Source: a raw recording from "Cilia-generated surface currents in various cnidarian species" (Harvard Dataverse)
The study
The authors filmed live cnidarians of many groups (corals, anemones, octocorals, hydrozoans, jellyfish and others), usually three specimens or colonies per species, after applying fluorescent beads to trace any water movement along the body surface. No treatments or controls are recorded.

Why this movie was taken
It is one recording of that survey, not chosen for what it shows. Eudendrium is a hydroid with tentacled polyps on stalks. A concentrated suspension of 1-5 µm beads was applied at an unrecorded time. This is magnified colour-camera video under red fluorescence lighting. Beads appear as bright dots, clumps or clouds, or as discs when out of focus; glow enlarges them. Cilia are not labelled and no tissue stain is recorded. Orientation and µm per pixel are unknown. The excerpt, chosen for a steady view, covers 31.0-51.0 s of a 100 s video: 300 frames, 0.0667 s apart, every second frame kept, shrunk 2.25x and cropped. Beads can also move by sinking, leftover flow or the animal's movements, and can stick in mucus; whole-view shifts and focus or brightness changes can come from the camera or operator.

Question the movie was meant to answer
Do beads near this hydroid's surface move, and if so, where, in what direction and how steadily?

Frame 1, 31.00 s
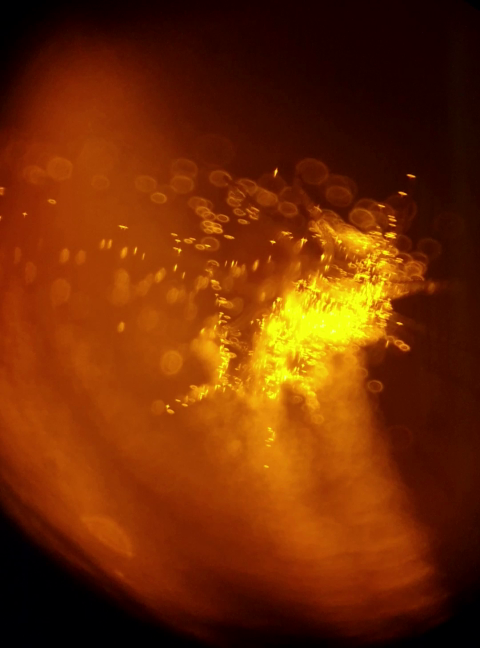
Eudendrium is a colonial hydroid whose feeding polyps sit on stalks sheathed in chitinous perisarc, each with a whorl of thread-like tentacles around a mobile, knob- or trumpet-shaped hypostome bearing the mouth. Two epithelia separated by mesoglea build the polyp: an epidermis with contractile epitheliomuscular cells and stinging nematocytes, and a gastrodermis that digests prey. In hydroids generally, flagellated gastrodermal cells stir fluid inside the gut cavity, and tentacles catch prey by contact. Whether the outer epidermis also drives water along its surface is what the beads test: sustained, directed transport hugging the tissue would favour cilia, whereas sinking, leftover flow or muscular bending should leave different patterns.

At this moment the polyp's crown probably lies under the dense bead mass, because short bead rows and a few thin processes, one faintly cross-banded like a tentacle, radiate from it. That suggests retention on tentacles or mucus, although recent application could also leave a dense cloud. The broad, blurred band extending from the mass resembles a stalk, but it is brighter than the water beside it. Unstained hydroid tissue should be dim, as the dark hydranth of another specimen in this survey is, so a plume of out-of-focus beads is more likely than tissue or ringed perisarc.

Other beads lie scattered at several depths, apparently in the surrounding water. One frame cannot establish flow, and elongated bead images may reflect optics rather than motion.

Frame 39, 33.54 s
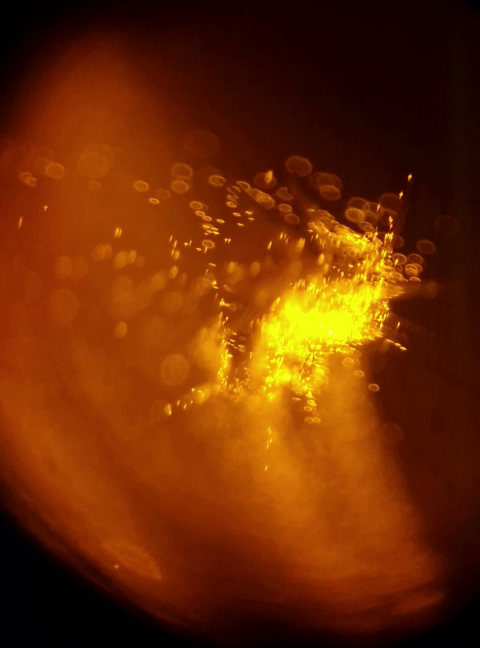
Eudendrium holds its crown beads while the water around it moves. The dense mass and the short rows beside it keep nearly the same arrangement over these 2.5 s, so their beads seem held on tissue, probably by surface coat, mucus or contact with tentacles, although slow transport inside the glare would be missed.

The broad, blurred band next to the crown is not still. Its cloudy texture streams continuously away from the crown, covering about a sixth of the mass's length in 2.5 s, and the haze beside it runs the same way. Tissue could not slide along itself like this, so the band is a plume of out-of-focus suspended beads rather than a stalk. Beads beyond the crown slide outward meanwhile, and small beads far to the side move away and then toward the plume's side, so the scattered beads include free tracers in moving water.

At the margin of the mass, beads now line up along a thin, straight process, best read as a tentacle carrying stuck particles; a second short string in front of the plume also sharpens. Bead images reverse their elongation from about 33.0 s, so a focus shift explains the sharpening, and tentacle extension is not needed. Focus cannot explain the plume, which streams before as well as after the shift.

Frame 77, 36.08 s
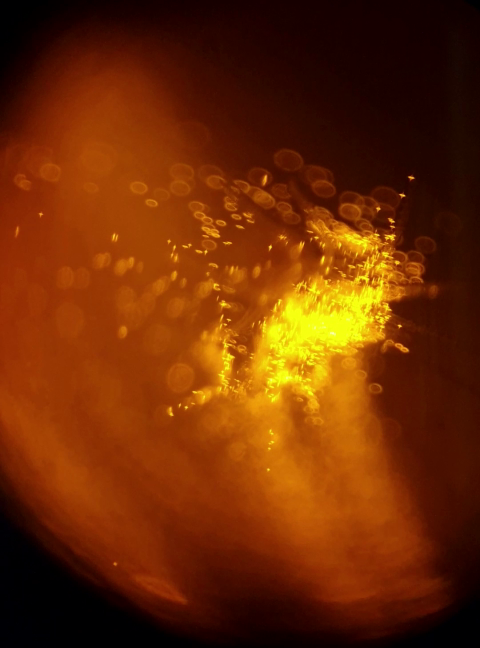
Eudendrium again holds its beads in place while a slow current carries others past. The dense mass, the row along the straight tentacle-like process and the small string in front of the plume keep their order and spacing, with no bead seen passing its neighbours. Adhesion to mucus or tentacle epidermis explains this better than ciliary transport, which should carry particles along the tissue, though the glare still hides the middle of the mass.

The plume continues to stream away from the crown at an unchanged pace, fastest in its outer part, with new cloudy texture appearing at the crown end as older texture leaves the view. Beads beyond the crown slide outward, those to the side sink past it, and blurred discs farther round curve toward the plume. These paths join into an arc around the stationary crown. The focus shift is essentially over by about 34.5 s and the anchored beads stay sharp, so refocusing cannot supply this motion.

The string and the discs at the plume's upper edge keep their places in front of moving haze, so they are probably attached to tentacles that are not themselves resolved. No stalk is visible from which to judge contraction or bending.

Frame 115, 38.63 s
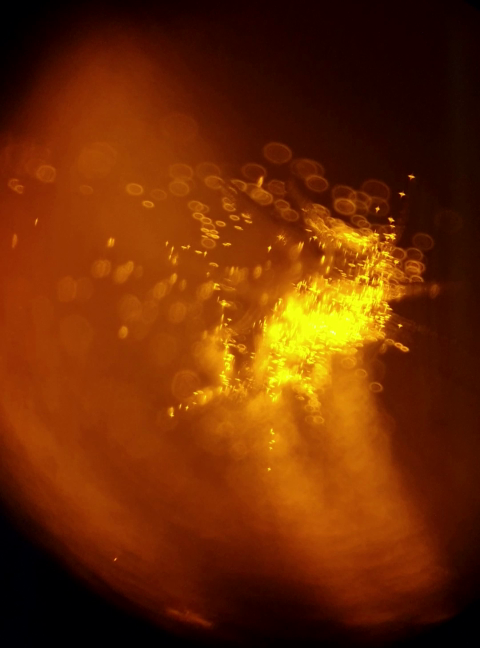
Eudendrium still retains its beads without transporting them along its surface: the mass, the straight tentacle-like process and the short string in front of the plume keep their bead order and nearly fixed positions. Steady ciliary transport along these surfaces should have separated neighbours by now, unless adhesion overrides it.

Free beads meanwhile keep circulating around the crown, slowly and without pulses. Those beyond the mass shift together, most at the far end and less toward the crown. Those far to the side move outward and then down past it, and blurred discs below them turn toward the plume, where the haze streams away fastest. Neighbouring anchored beads stay both sharp and still, so neither refocusing nor a shift of the whole view explains this. A tentacle bending from its base could move one group of beads, but not all of these in a smoothly turning sequence that includes the haze itself.

Speed falls toward the crown, as expected where water slows against a fixed body. The source of the current lies outside what can be seen: leftover flow from adding the beads, or convection, is likelier than cilia on the crown.

A row of beads on the flank nearest the drifting discs yields very slightly in the direction of the local current, so its tentacle is probably flexible rather than actively contracting.

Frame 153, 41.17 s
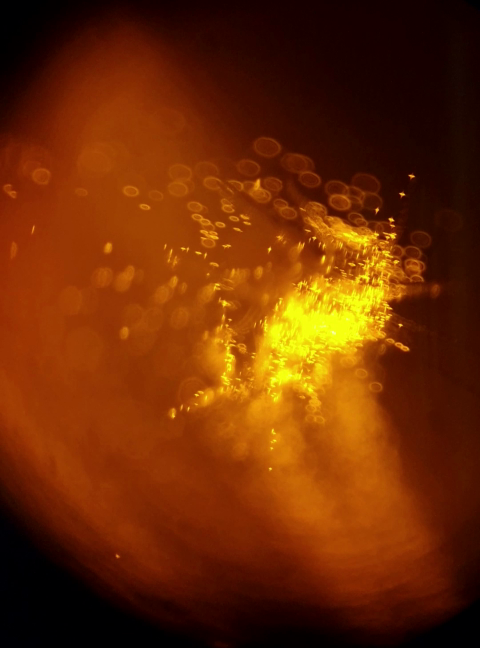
Eudendrium keeps its beads stuck at the crown with no surface transport. The dense mass, the straight tentacle-like process, the string in front of the plume and two discs at the plume's upper edge all stay within a bead's width or so of where they were. None is visibly shed or passed along, so particle retention has now lasted about 10 s.

The current around it keeps its course. Beads beyond the crown move outward, side beads turn past it, blurred discs curve toward the plume, and the plume's haze streams away from the crown, by about a sixth of the mass's length in 2.5 s. The direction of travel turns through nearly half a circle from the far side of the crown to the plume. A tilt should shift beads along one common axis, and turning the whole specimen would carry the crown's outer rows too. A circulating body of water fits both the turning and the stillness of the crown.

One side bead comes to its sharpest as it travels, while nearby anchored beads hold their focus, so the water also carries beads through depth. Beads this slow near the tissue and faster away from it give no sign that the crown's epidermis is driving them.

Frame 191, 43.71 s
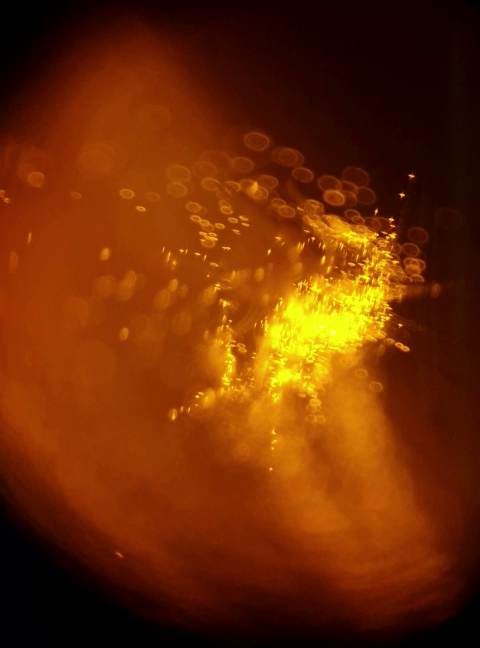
Eudendrium still holds its crown beads in place. The outermost beads along the straight tentacle-like process, the beads at the crown's opposite side and the string in front of the plume have shifted by no more than a fraction of a bead, so adhesion to tentacles or mucus continues without visible surface transport.

Away from the crown, the slow, steady current persists as a partial arc. Beads beyond the crown move outward, those far to the side move outward and then down past it, and blurred discs below them curve back to run alongside the plume. Shifts are smallest near the crown and largest in the plume and the haze beyond it. Cilia on crown tissue should move water fastest close to that tissue, so this gradient argues against ciliary driving there.

A weak eddy fits the arc, and the beads moving through focus show that it has depth: a side bead that was sharp now blurs while the anchored beads stay sharp. The darker stripe within the plume, downstream of a bead-bearing process, may be a wake of clearer water sheltered by it. The stripe lies in flowing haze, so it is no evidence of contraction or of a fold in tissue.

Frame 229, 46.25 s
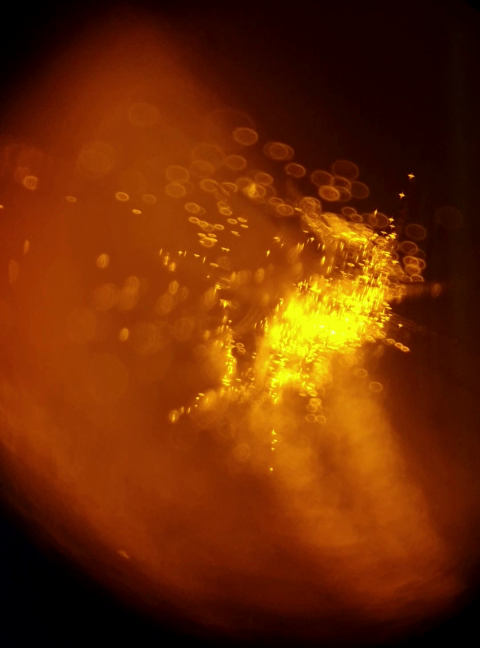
Eudendrium keeps its beads anchored at the crown for a further 2.5 s. The dense mass, the straight tentacle-like process, the string in front of the plume and the two discs at the plume's upper edge stay put, with no bead visibly shed or passed along. This again favours adhesion to mucus or epidermis over surface transport by cilia, although the glare could still hide fine motion.

Away from the crown the arc continues slowly and without pulses. Outer beads beyond the crown shift outward, those far to the side move down past it, and the faintest discs curve toward the plume. The plume's lower bright patch and dark stripe travel away from the crown with the haze around them, so they are parcels of denser and sparser bead suspension being carried along, not parts of a stalk. Stalk elongation or tilt is therefore not needed to explain their movement.

The plume's outer part now streams somewhat more slowly than at the start, by roughly a quarter. A leftover current running down would do this, whereas steadily beating cilia should not, but changes in bead depth could also lower the apparent speed. The bead row on the crown's flank yields slightly more in the direction of the current, probably through passive bending of a tentacle.

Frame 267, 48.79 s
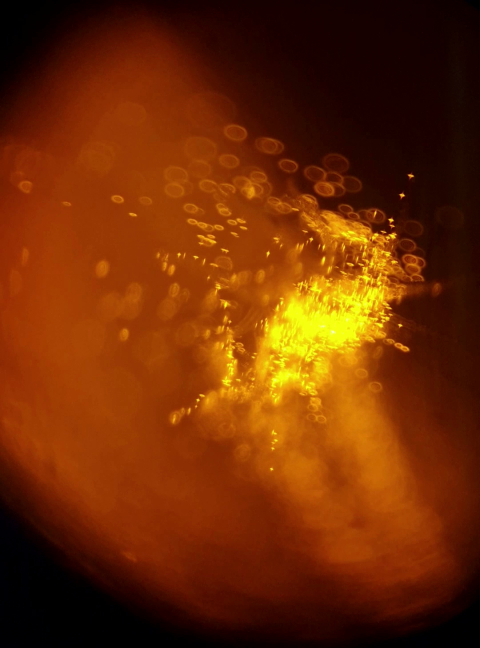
Eudendrium still holds its crown beads fast. The outermost beads on the straight tentacle-like process and the string in front of the plume stay within about a bead's width, without visible shedding or passing, so adhesion to mucus or epidermis now outlasts almost 18 s with no sign of surface transport.

The surrounding arc continues smoothly. Outer beads beyond the crown shift outward, while the faintest side discs move toward the plume and onward alongside it. Beads elongated in opposite ways lie on opposite sides of focus and on opposite limbs of the arc. Some pass from one state toward the other as they travel, while anchored beads keep their focus. That favours an eddy turning through depth over a tilt of specimen or view.

The plume streams on, slowly near the crown and about twice as fast in its outer part. A dark spot sharpens within it and travels away with the surrounding haze, so it is more likely a gap in the bead suspension or an object carried in it than a fold in tissue. The water gains speed with distance from the animal, as if slowed by the crown rather than propelled by it. No stalk is resolved, so neither elongation nor contraction can be judged.

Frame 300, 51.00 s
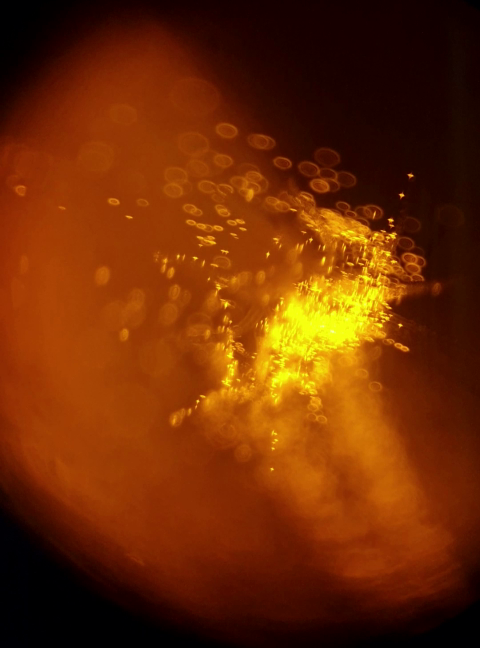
Eudendrium ends the excerpt with its crown beads still anchored. The dense mass, the straight tentacle-like process, the string in front of the plume and the discs at its upper edge stay in order, with no visible shedding. Adhesion to mucus or epidermis over 20 s gives no sign of ciliary transport here, but stuck beads cannot test for it fully: moving water needs free tracers, and glare hides the centre.

Free tracers are present farther out, and they still circulate. Beads beyond the crown move outward, small beads far to the side drift outward and down past it, and the plume's shading streams away from the crown. A bead that was sharp at the side earlier is now a broad, faint disc, while anchored beads nearby are as sharp as before. Speed grows with distance from the crown, so the current seems to pass a passive polyp, although its source is not visible.

One bead row on the crown's flank has swung slowly over the excerpt, most at its tip, in the direction of the local current. Passive bending of a tentacle fits; a slow active movement cannot be excluded. The fold-like lines at the plume's far end belong to the moving haze, so there is no evidence of epitheliomuscular contraction there.

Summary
Eudendrium polyps catch food with tentacles around the mouth. Contractile epitheliomuscular cells move the body, and surface coat or mucus can hold particles. From 31 to 51 s, a dense bead mass, probably on a tentacle crown, stayed in place. So did a straight tentacle-like row and a short string. Adhesion explains this best. Focus changed mainly around 33 s.

Water around the crown moved slowly and smoothly throughout. Beads beyond the crown travelled outward, those to the side turned down past it, and blurred discs curved round to run with a broad plume of out-of-focus beads streaming away from the crown. That plume resembles a stalk, but its texture flows along its length, replacing most of itself within 20 s, and another specimen's hydranth is dark, not bright. No stalk is resolved here, so contraction of the column cannot be judged.

Direction turned through nearly half a circle, and several beads passed through focus while anchored beads stayed sharp. Circulation past a stationary polyp therefore fits far better than tilt or refocusing. One bead row on the crown's flank bent slowly with the current, probably passively.

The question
The movie answers this largely. Beads on the crown show no sustained transport: their order and spacing persist at 31.00, 36.08, 41.17, 46.25 and 51.00 s. Beads away from it move steadily and without pulses along an arc and in the plume. Near the mass the plume is slow; in its outer part it covers about a sixth of the mass's length every 2.5 s, easing by roughly a quarter by the end.

Coral epidermal cilia make vortices close to the tissue (PMC7200650). Here speed is lowest next to the crown and rises with distance, which argues against crown cilia driving the flow, but does not exclude weak ciliary flow within the glare or from other tissue. Leftover flow from adding beads, or warming by the lamp, fits better. In specimen 3 free beads likewise stream past a crown whose beads stay put. Stuck beads cannot report water flow, and there is no killed or empty-dish control.

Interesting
1. Beads stay stuck on the crown for 20 s beside water that keeps moving. Retention is fairly certain, its cause is not: mucus, surface coat or nematocyst-bearing tentacle epidermis could each hold them. Lectin staining, evenly mixed beads and gentle rinsing would test this.

2. Side beads follow curved paths through depth (36.08-51.00 s) while crown beads stay fixed and in focus, showing three-dimensional circulation with a slow layer around the polyp. Confidence is high for the flow and low for its source. Killed polyps, empty dishes and dimmer light would separate ciliary flow, leftover eddies and convection.

3. The crown carries many particles for 20 s without visible tentacle folding toward a mouth; the only bending seen follows the current. Inert beads may lack the chemical cues that trigger feeding in other hydroids, or the polyp may be unresponsive. Confidence is low, since tentacles and mouth are poorly resolved. Comparing plain beads, prey-extract-coated beads and live prey in transmitted light would test this.

